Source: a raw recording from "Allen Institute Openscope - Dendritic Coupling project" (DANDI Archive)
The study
Awake, head-fixed mice, free to run on a wheel, watch visual sequences that they were habituated to and whose patterns are violated in later sessions. Two depths of visual cortex are imaged at once to compare apical dendrites with cell bodies.

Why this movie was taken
It is one of many recordings in the collection, not chosen for what it shows, and may be uneventful. Male mouse 631188 (Rbp4-Cre;Camk2a-tTA;Ai93, 149 days old), primary visual cortex; layer 5 pyramidal neurons express GCaMP6f, brighter when calcium rises with activity. Left: nominal depth 20 µm, aimed at apical dendrites. Right: 295 µm, aimed at cell bodies. A bright cell can ghost at the same spot in the other panel (crosstalk). Two-photon, 10.7 Hz, 3 raw frames averaged per frame; 160 frames, 0 to 44.41 s. Motion-corrected and denoised by the authors; fixed contrast set separately per panel, gamma 0.7, so brightness cannot be compared between panels. Scale not recorded. Natural movies, with 1 s blanks between: 'worms' forward then reversed 0.7-9.7 s; 'Touch of Evil' forward then reversed 10.7-19.8 s; 'flower' reversed then forward 20.8-29.8 s; 'Touch of Evil' forward 30.8-39.8 s; 'flower' forward then reversed 40.8-44.4 s. Recorded running speed is about 0 throughout (one 2.2 s bin, 6.6-8.8 s, averages 1 cm/s).

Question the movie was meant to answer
Does activity in apical dendrites and in cell bodies, and the coupling between them, depend on how well the visual input matches predictions?

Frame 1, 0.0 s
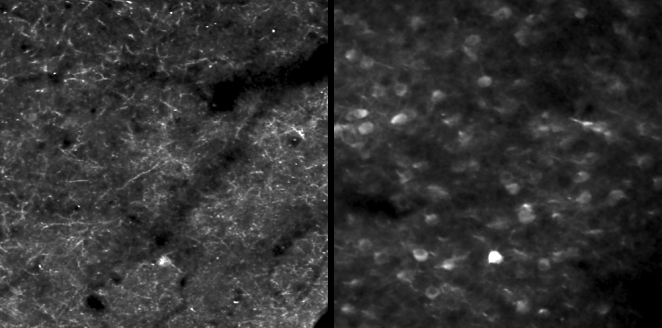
Layer 5 pyramidal neurons span the cortex. Each cell body sends an apical dendrite up to layer 1, where it branches into a tuft. In other work, feedback from higher areas and thalamus arrives largely on the tufts, while the basal dendrites and soma receive more local and feedforward drive. Dendritic calcium spikes and back-propagating action potentials can link the two compartments, and the experiment asks whether that link depends on how well the visual input matches prediction. GCaMP6f reports the calcium that follows spiking or dendritic events.

The superficial plane shows a mesh of thin tuft branches, cut by unlabelled channels that are probably pial and penetrating blood vessels; one short branch beyond the vessel is lit. The deeper plane holds scattered somata, several of them rings because GCaMP6f is largely kept out of the nucleus, with short pieces of dendrite between them.

The first listed movie has not begun and the mouse is still. The activity may be spontaneous, but an earlier movie, if there was one, would have ended only about a third of a second before, so a visual origin is not excluded. Most somata are dim, but one is saturated throughout. It may be firing a burst, or it may be an overfilled, unhealthy cell with a chronically high signal; only its time course can separate these. The glow at its matching spot among the tufts is probably crosstalk, not a dendrite.

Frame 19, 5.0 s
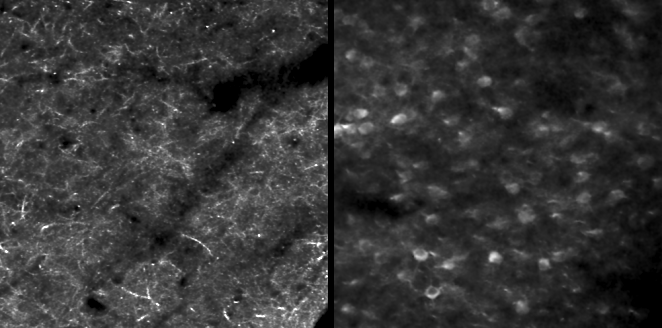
The layer 5 neurons fire in sparse, staggered events. The saturated soma dims over about 2.5 s, then levels off, as GCaMP6f does when calcium is cleared after a burst. This favours real activity over a chronically overfilled cell, though its residual brightness leaves some doubt. The glow at its matching spot among the tufts fades with it, supporting crosstalk.

Other somata take turns. The strongest saturates by 1.1 s, about 0.4 s after "worms" begins, clears, and fires again near 3.6 s. A neighbour of the dimming cell peaks near 2.0 s and again at 3.6 s, and a ring-shaped cell peaks near 3.4 s. The first burst could be an onset response, but its repeat in mid-movie has no such trigger, and one presentation cannot separate visual responses from spontaneous firing.

The tufts change most abruptly. After one brief branch at 3.9 s, several separate branches in one half of the plane light up between 4.7 and 5.0 s along visible lengths, one of them forked. Calcium probably entered whole branches through dendritic spikes or back-propagating action potentials. They could belong to one broad tuft or to several neurons, and their parent somata cannot be identified here.

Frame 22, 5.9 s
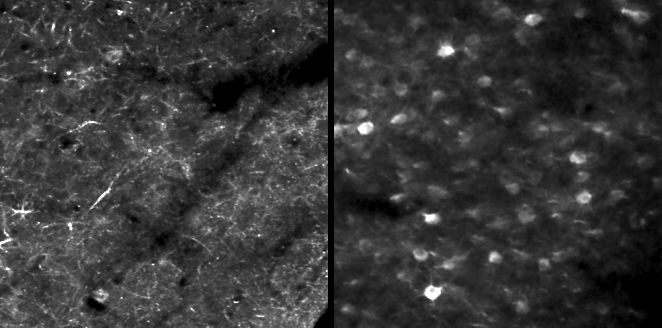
Several layer 5 neurons now fire strongly within about half a second of one another, a denser round of activity than before. One ring-shaped soma jumps by 5.3 s, along with the thin process joined to it, probably a dendrite, so calcium rises in soma and process together as expected when spikes invade dendrites. It peaks near 5.6 s and has begun to dim by 5.9 s. Two distant somata are bright by 5.6 s, and several more by 5.9 s, so recruitment is staggered and scattered.

Among the tufts, the branches lit at 5.0 s strengthen at 5.3 s and then fade, while a different set, including a long straight branch, lights by 5.9 s. Different dendrites are probably active in turn. The glow opposite the ring-shaped soma is probably crosstalk, but the long branch matches no soma's shape.

If the two halves of "worms" are equal, it reverses near 5.2 s. The first tuft events precede that, and one trial cannot link the somatic firing to it.

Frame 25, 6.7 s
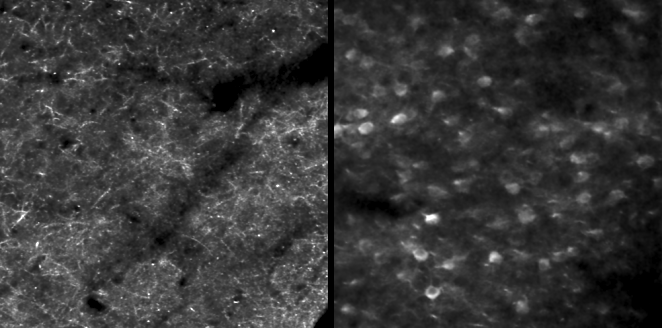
The round of firing ends and calcium is cleared, mostly within about half a second. The ring-shaped soma that led the burst dims steadily, and its dark nucleus stands out again, as expected of a healthy cell that excludes GCaMP6f from the nucleus. The late-recruited somata also fall, one of them only after brightening a little further at 6.1 s, so the cells stop out of step as well as start out of step. One compact soma, dim until 5.6 s, peaks at 6.1 s and is still mostly bright at 6.7 s, so it probably fired longer or later than the rest. Another ring-shaped cell near it brightens modestly, with small processes beside it lighting at 6.7 s.

The long tuft branch and the curved one near it fade largely by 6.4 s, so their events were brief. By 6.7 s other short branches have lit elsewhere, one close to the fading star-shaped cluster but running differently, probably separate dendrites. "Worms" continues, and slight wheel movement falls in the bin starting at 6.6 s, so arousal could contribute to these late events.

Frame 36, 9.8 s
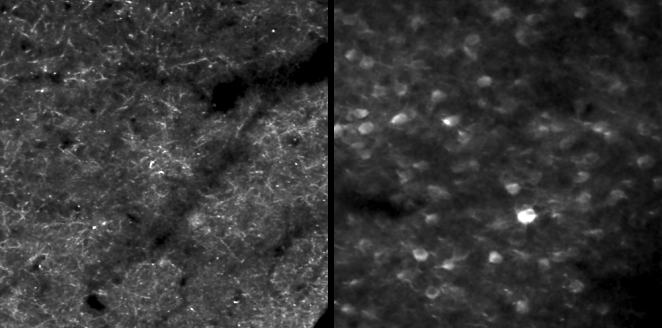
A second wave of tuft activity sweeps layer 1, about as extensive as the first. The short branches already lit at 6.7 s reach their peak with long branches far from them, across the dark vessel, at 7.0 s; most have faded by 7.5 s. Because only selected branches brighten, tissue movement is an unlikely cause. Several layer 5 neurons probably had dendritic or back-propagating spikes together. The slight wheel movement falls in this bin, so arousal may contribute, as may the movie.

Below, a different set of somata fires with the wave: one is bright at 7.0 s, peaks at 7.3 s and decays over about 1 s, while a few others rise more weakly. Small bright points in the deeper plane, probably dendrites cut across, light in step with the tufts. The compact soma left bright at 6.7 s clears.

Quiet follows, apart from brief, short tuft segments at 8.1–8.7 s. Between 9.2 and 9.8 s one large soma jumps to saturation, a smaller one brightens and a curved tuft branch lights with a few short segments. None lies opposite either soma, so they are not crosstalk, and timing makes the large cell a possible parent. "Worms" ended at 9.7 s, too close to call this an offset response.

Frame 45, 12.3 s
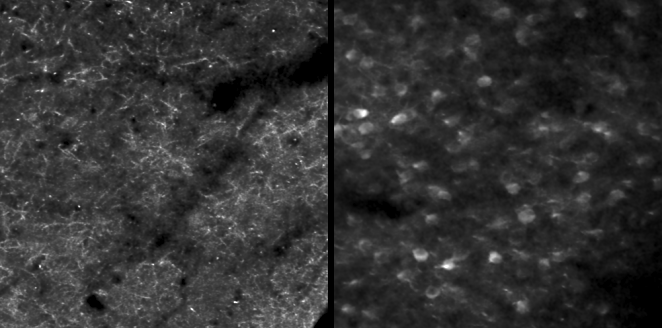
The layer 5 somata keep firing one after another while the tufts fall mostly quiet, so somatic activity here has little visible counterpart in layer 1. The large soma that was saturated at 9.8 s stays so at 10.1 s, then dims and nears baseline by 12.3 s; the curved tuft branch fades sooner, by 10.6 s.

During the blank, another soma jumps to saturation by 10.6 s and a thin process beside it lights, probably its dendrite. It decays slowly, perhaps because it fires on. As it precedes "Touch of Evil", it cannot be a response to that movie.

After onset at 10.7 s, two more somata are bright at 11.2 s, a star-shaped one peaks at 11.5 s, and another rises weakly at 11.7 s. These could be visual responses or spontaneous firing.

Diffuse tuft-plane glows opposite the strongest somata are probably crosstalk, but a short segment lit at 11.2–11.5 s matches no soma. The firing cells may have spiked without strong tuft calcium, or their tufts may lie outside this plane.

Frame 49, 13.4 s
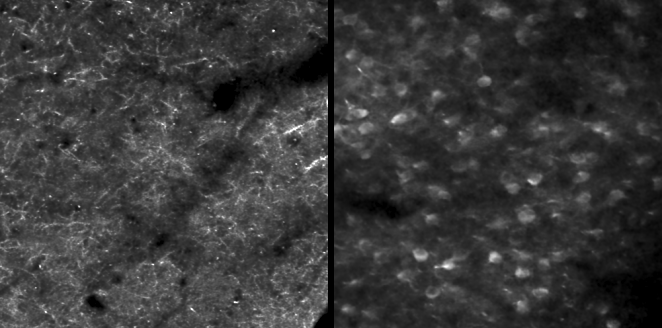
After about half a second of quiet, the layer 5 network starts another round of activity, this time in both compartments. Until 12.8 s the somata mostly hold or clear calcium, and the brightest remaining one dims steadily. At 13.1 s two roughly parallel tuft branches beyond the vessel begin to light, and both are much stronger by 13.4 s. No soma in the deeper plane matches their thin, extended shapes, so they are probably real dendritic events, in one tuft or two.

Several scattered somata, at most faint at 13.1 s, brighten by 13.4 s. The strongest fills its rim but not its nucleus, as a fresh burst would. The tufts show first, but only by about one frame, and the parent cells are unknown, so this does not show dendrites driving somata.

"Touch of Evil" has been playing for over 2 s and the mouse is still. A scene feature could have recruited these cells together, but one pass cannot exclude spontaneous activity.

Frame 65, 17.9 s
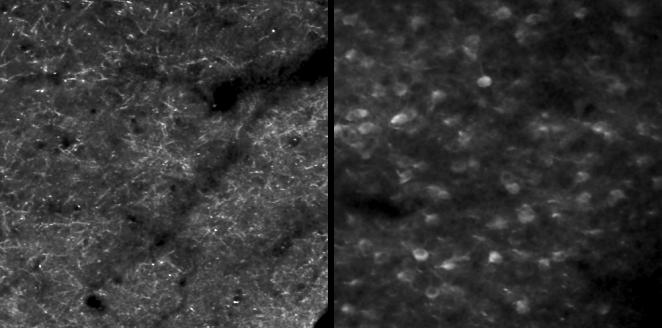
The joint round breaks up, and the layer 5 neurons return to firing one or a few at a time. The parallel tuft branches have faded by 13.7 s and most of the somata lit with them by 14.2 s, when a soma beside the dark vessel saturates. A short thick tuft segment and a branch at the field's edge light with it and fade by 14.8 s; neither lies opposite the soma, so they are probably real dendrites. The soma peaks near 14.5 s and is about a third as bright above its baseline by 15.6 s.

A round soma farther off begins to rise at 15.1 s and is saturated by 15.4 s together with the thin process joined to it, so calcium rose in both, probably from a burst invading the dendrite. It clears over about 2 s and is still slightly raised at 17.9 s. The faint tuft-plane glow opposite it is probably crosstalk.

Short segments and beads light across one region of layer 1 at 16.2 s, weaken at 16.5 s as another soma brightens, and are gone by 17.0 s, so a sparse tuft was probably briefly active. Two other cells and one distant tuft branch are bright at 17.0 s, then quiet.

"Touch of Evil" probably reverses near 15.2 s, but the round soma is already rising at about that moment, so its burst cannot be credited to the reversal.

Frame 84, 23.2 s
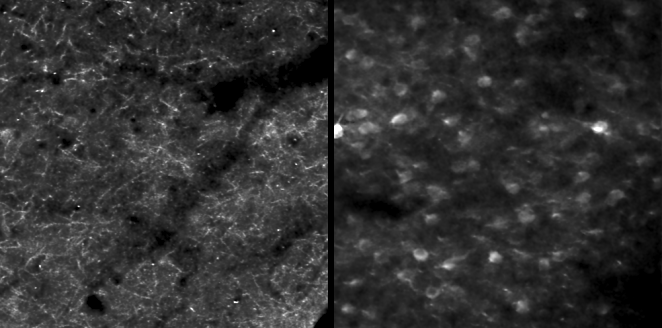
The layer 5 neurons break a quiet spell with a two-step event that starts in layer 1. Tufts stay near baseline through 18.7 s, and so do almost all somata. At 19.0 s short branches light along one border of layer 1 and at its edges, with a thin process in the deeper plane but no strongly active soma. A star-shaped soma beside the dark vessel rises at 19.3 s and saturates by 19.6 s, with its proximal dendrites visible, as expected of a strong burst whose spikes invade them.

A second set of branches, nearer the middle of layer 1, lights only at 19.6 s, as another soma brightens strongly and the first set fades. The two sets are probably separate tufts recruited about half a second apart. They match no soma's shape, whereas the faint glow opposite the star-shaped cell is probably crosstalk. The order does not show dendrites driving somata, because the lit branches cannot be traced to these cells. The tufts are dark by 20.4 s; the star-shaped soma clears more slowly, nearing baseline by about 22 s.

All this begins before the end of "Touch of Evil". A different soma, raised since 19.0 s, peaks near 20.7 s, just before "flower" begins. About 2 s into "flower", one soma brightens at 22.6 s and two widely separated ones by 23.2 s without clear tuft activity, so somatic firing again appears largely alone.

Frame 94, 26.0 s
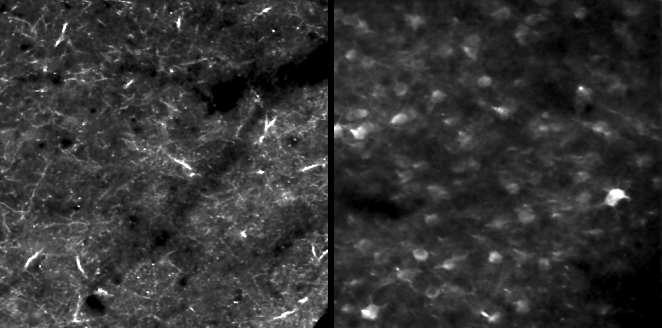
The layer 5 network moves from calm to a widespread tuft event, comparable in extent to the two waves during "worms". Until 25.4 s calcium is mostly being cleared: the two somata bright at 23.2 s dim, the one with a visible process still slightly raised. Small events interrupt this, with short tuft segments lit at 24.6–25.1 s and one soma in a cluster rising near 25.1 s and staying bright.

At 25.7 s tuft segments and a few somata are faintly raised, and by 26.0 s more than a dozen separate segments are bright on both sides of the vessel, including one lit at 24.9 s. Below, one soma saturates along with stubs of its dendrites, and several distant somata brighten. Selective brightening of thin branches argues against movement or crosstalk. Dendritic or back-propagating spikes probably invaded one broad tuft or several. Tufts are further along at 25.7 s, but somatic calcium rises more slowly in these neurons (PMC6974354), so the order of firing is unresolved.

If its halves are equal, "flower" switches from reversed to forward near 25.3 s. The event follows closely, as the somatic round did in "worms", but "Touch of Evil" showed no comparable round, so spontaneous synchrony remains possible.

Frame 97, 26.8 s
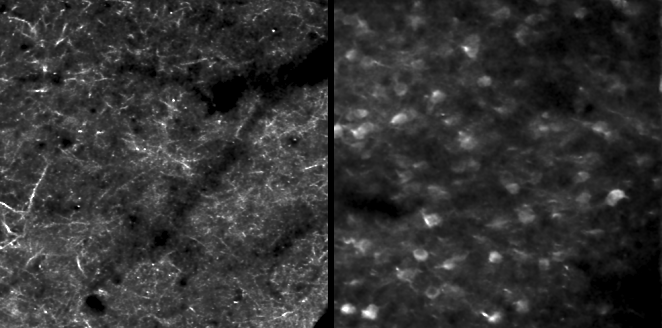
The widespread tuft event ends while the layer 5 network recruits a second group of neurons. The scattered tuft segments stay bright through 26.3 s, weaken together by 26.5 s and are mostly gone by 26.8 s. This shared rise and fall fits one broad tuft or several activated by a common input. The soma that saturated with them dims over the same period but remains raised.

A long, branched dendrite follows different timing. It is only faint at 26.0 s, brightens along much of its length at 26.3 s, peaks near 26.5 s and then fades. Nothing in the deeper plane matches its shape, so it is probably a real dendritic event, in a separate neuron or a later-recruited tuft.

Two somata also rise at 26.3 s, one beside the dark vessel with a process lit, and another with a wavy process follows at 26.5 s. Coupling to the late dendrite is possible but cannot be traced. "Flower" continues, so a scene feature or spontaneous spread could explain the staggered recruitment.

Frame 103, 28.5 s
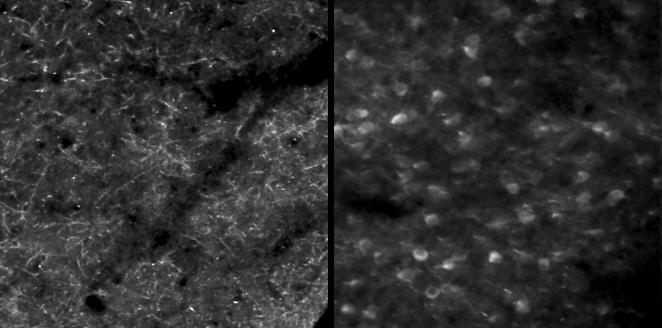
The layer 5 network adds a third group of dendrites and neurons, then falls quiet, so the activity around the middle of "flower" passes from group to group instead of ending at once. The long branched dendrite fades by 27.4 s while others take over: a cluster of short segments, already faintly raised at 26.8 s, is bright by 27.1 s, and a curved branch beside the vessel and a long branch beyond it peak near 27.4 s. All are mostly faded by 27.9 s. Their similar timing across the vessel suggests shared input, or one broad tuft.

Below, a soma only slightly raised at 26.8 s saturates at 27.1 s and clears over the next second, and two neighbours brighten more weakly. A further soma and the bright point beside it peak together at 27.4 s; the point may be a dendrite cut across. Somata and tufts rise within a frame or so of each other, consistent with coupling, but none of the lit branches can be traced to these cells. By 28.5 s "flower" still plays, yet both compartments are calm, so ongoing visual input alone does not sustain the activity.

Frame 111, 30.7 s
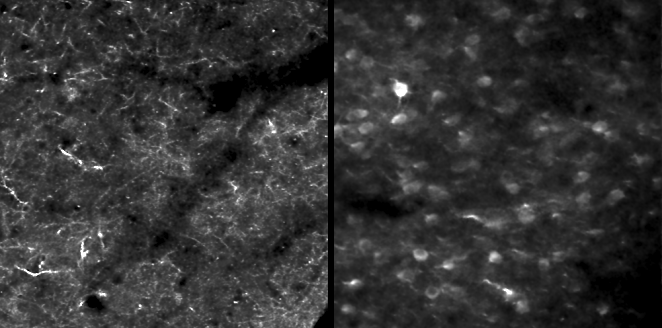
The layer 5 network stays mostly calm as "flower" ends, then produces a strong event in both compartments during the blank. One short event comes first: at 28.8 s a curved tuft branch beside the vessel, a group of short segments and one soma brighten, and most have faded by 29.3 s. A small soma or dendrite then rises at 29.6 s and stays raised, perhaps through repeated firing.

By 30.4 s several separate tuft branches in one half of layer 1 begin to light, while a ring-shaped soma brightens modestly. By 30.7 s the branches are intense, with weaker ones across the vessel, and the soma has saturated, nucleus included, with its proximal processes visible. Other deep processes, probably dendrites, light too. The diffuse tuft-plane glow opposite the soma is probably crosstalk, but the thin branches are not.

This shared, accelerating rise fits soma–tuft coupling, though the branches cannot be traced to that cell. It begins before "Touch of Evil" restarts at 30.8 s, so that movie cannot have triggered it; an offset response or spontaneous activity could.

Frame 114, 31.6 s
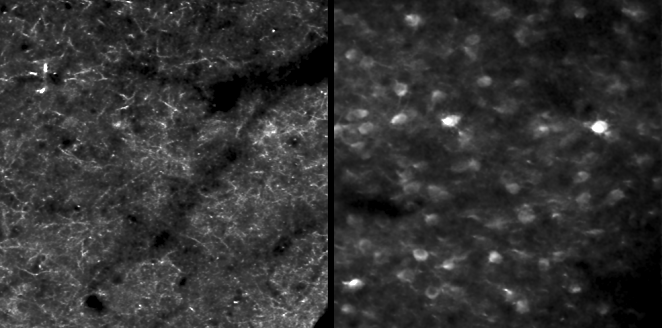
The layer 5 network hands activity from the blank-period group to a new one as "Touch of Evil" restarts. The earlier tuft branches weaken by 31.0 s and are mostly dark by 31.3 s. Their companion soma stays saturated slightly longer, then clears until its dimmer nucleus shows again, so calcium outlasts the tuft event in the soma.

A compact cluster of thick, short tuft segments is faintly lit at 31.0 s and intense by 31.3–31.6 s. It matches no soma in the deeper plane, so it is probably one dendrite branching through layer 1. Below, one soma rises at 31.0 s and saturates by 31.3 s, while a distant one saturates by 31.6 s; the diffuse tuft-plane glows opposite both are probably crosstalk.

This recruitment follows onset by a few tenths of a second, as somatic firing did at this movie's first opening. The cells differ, however: none of the somata bright at 11.2–11.5 s is among those firing now. Repetition of the timing without the cells weakens the case for a fixed response to the opening scene, though an onset effect on the wider network remains possible.

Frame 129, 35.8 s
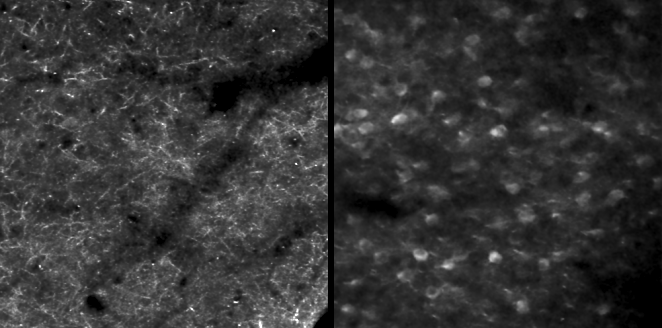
The layer 5 network goes quiet for roughly three seconds while "Touch of Evil" keeps playing, then begins to fire again in a few cells. The thick tuft cluster is dark by 32.4 s. Of the brightest somata, two have largely cleared by then, while the third dims until about 33.5 s, perhaps after a longer burst or a larger calcium load. A few other somata stay moderately bright without changing, more like differences in expression or resting calcium than firing.

At 13.4 s, about 2.7 s into this movie's first forward run, both compartments were active; at the matching moment here, near 33.5 s, both are calm. This weakens the idea that a scene feature drove that round, though adaptation or a different brain state could also silence it.

By 35.8 s one quiet soma has brightened, its rim more than its centre, while short tuft segments light in a distant corner of layer 1. No bright soma lies opposite them, so they are probably real dendritic activity. If the forward clip repeats, its restart falls near 35.3 s, but one pass cannot link them.

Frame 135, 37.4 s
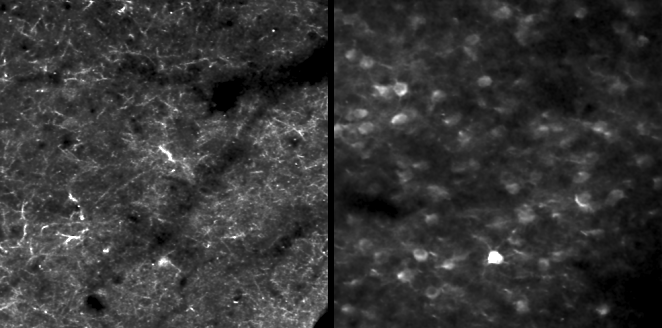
The layer 5 network leaves its quiet spell in a relay, with dendrites and somata recruited one set after another over about a second. The soma raised at 35.8 s holds through 36.0 s and then clears gradually. A branch beyond the vessel begins to light at 36.3 s and is bright by 36.6 s, while a soma with a thick process starts to rise, saturating by 36.9 s. A thick short tuft branch nearer the vessel lights at 36.9 s and stays bright as the first branch fades, so these are probably separate dendritic events.

By 37.4 s several branches in another part of layer 1 are intense, and a neighbour of the soma with the thick process brightens as that cell dims. A soma moderately bright at rest jumps to saturation with its dendrites visible, so its raised baseline did not mean an unresponsive cell. The round glow opposite it is probably crosstalk, but the branches match no soma.

If the clip restarted near 35.3 s, the equivalent moments of both earlier forward runs were mostly quiet, favouring spontaneous or state-dependent recruitment over a fixed scene response.

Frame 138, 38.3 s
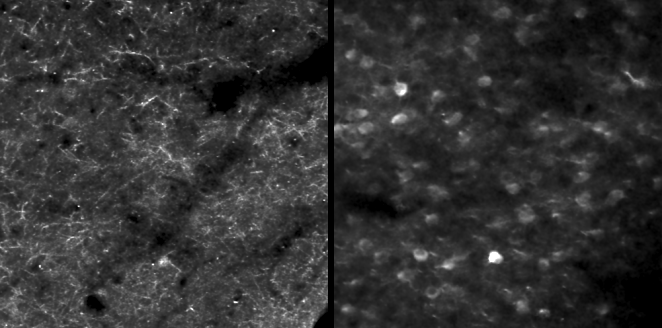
The layer 5 relay passes to another set of cells while the first tufts clear calcium. The branches that were intense at 37.4 s hold through 37.7 s, fall together by 38.0 s and are nearly at baseline by 38.3 s; the thick branch nearer the vessel follows the same course. Their shared decline suggests that a common event ended, in one tuft or several.

Below, the neighbour that was brightening at 37.4 s saturates at 37.7 s with a thin process lit, as expected of a burst invading its dendrite, and has begun clearing by 38.3 s. The cell that jumped at 37.4 s peaks at 37.7 s and is also clearing by 38.3 s, when only part of its body is still saturated and its dendrites have faded.

New processes rise as the others fall. A short tuft branch lights at 37.7 s and a long curved one by 38.0 s, while a process in the deeper plane, probably a dendrite, strengthens through 38.3 s. None can be traced to a firing soma, and "Touch of Evil" continues without a change that explains this handover.

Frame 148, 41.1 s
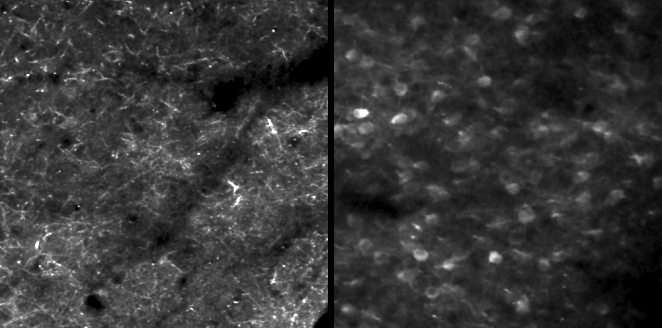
The layer 5 network clears calcium for about two seconds, then starts a widespread tuft event around the opening of "flower". The late tuft branch, the deep process and the soma with the thin process have largely faded by 38.8 s. The cell that saturated at 37.4 s keeps dimming and approaches its raised baseline by 40.2 s, consistent with a large calcium load or prolonged firing.

During the blank, one soma rises at 40.2 s and saturates by 40.5 s, while the tufts stay quiet, so its burst has no visible layer 1 counterpart.

Tuft segments are faintly raised at 40.8 s, and by 41.1 s several thick ones are intense on both sides of the vessel, with smaller ones near the field's edges. The deeper plane shows modest partners: a few bright points, a star-shaped process and a weakly raised soma. About a third of the lit tuft area also lit in the wave at 7.0 s, during "worms", and the same deep points and the same soma rose then too. They are candidates for parts of the same neurons, with some bright points perhaps dendrites of cells below the plane.

The first faint rise coincides with movie onset at 40.8 s, so a visual trigger is possible. But many of these dendrites fired earlier in a different movie, so "flower" itself is not what they require.

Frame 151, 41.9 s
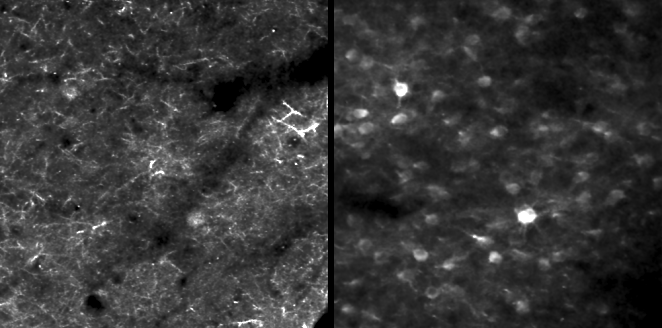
The layer 5 network hands activity from the tuft group active at the "flower" opening to a second set, this time with strong somatic partners. The first thick segments have faded by 41.6 s, as have the bright points in the deeper plane, and the soma that fired in the blank keeps clearing. A forked structure beyond the vessel is bright by 41.6 s and intense by 41.9 s, when separate segments also light across the vessel and at the field's edge. Only one limb of the fork lit at 36.6 s, so it may be two crossing dendrites.

Two distant somata saturate only between 41.6 and 41.9 s, one with dendrites radiating all round it, as expected of a strong burst invading them. The tuft-plane glows opposite both are probably crosstalk. A curved branch and short segments that lit when the radiating cell saturated at 9.8 s light with it again, and are clearly lit at no other time. They stayed dark at 7.5 s, when the same cell rose less. They probably belong to its tuft, as strong somatic events reach the tuft more reliably than weak ones (PMC6974354).

If its first forward run began near 25.3 s, "flower" has now twice been followed by widespread tuft activity within about a second. The dendrites lit near 26 s were mostly different ones, so a fixed scene response is not supported.

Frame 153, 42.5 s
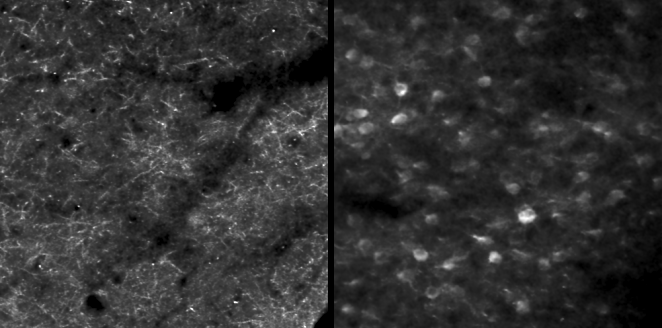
The second tuft group and its partner somata stop together, and the layer 5 network clears calcium with no new group taking over. The forked structure is weaker along its whole length by 42.2 s and only slightly raised at 42.5 s. Its parts fall at different speeds: the limb that lit alone at 36.6 s drops to about a third by 42.2 s, the thin upper arms to about half, and the thick limb, which was partly saturated, the least. Thickness does not explain this order, because the thin arms keep about as much signal as the thick limb at 42.5 s. Two overlapping dendrites that stopped at slightly different times would fit. The segments across the vessel and at the field's edge fade over the same period, which fits the end of a shared event.

The two somata clear more slowly. One already shows its dimmer nucleus at 42.5 s, while the cell with radiating dendrites stays saturated through 42.2 s and is still raised after those dendrites have faded. The tuft-plane glows opposite them weaken too, supporting crosstalk.

"Flower" keeps playing, so, as in its earlier pass, continued visual input alone does not sustain the activity.

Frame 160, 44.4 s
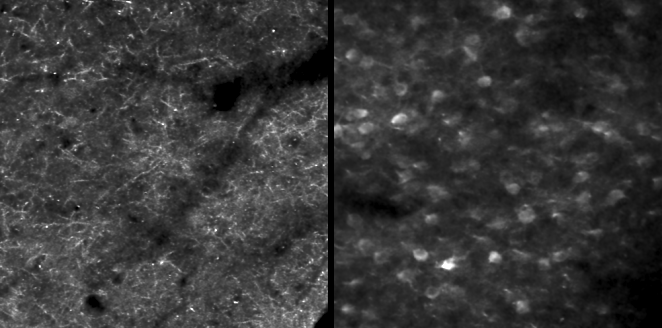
The layer 5 network spends most of this interval clearing calcium, then ends the recording with new somatic firing. The soma with radiating dendrites falls steeply by 42.7 s and is close to baseline by 43.6 s, its dimmer nucleus visible again, which suggests its burst had stopped. The other saturated soma and a short process in the deeper plane clear over the same period.

A soma with a tapering process, moderately bright at rest, strengthens slightly at 44.1 s and saturates at 44.4 s, while a distant soma brightens. Layer 1 shows no comparable event, so this firing has little visible tuft counterpart, though the tufts may lie outside the imaged plane and the recording ends before any later response could appear.

If the forward runs are aligned as before, this moment matches 28.8 s, when one soma and a few tuft branches were active. A scene-linked response is possible, but the cells may differ and the tufts did not repeat their part.

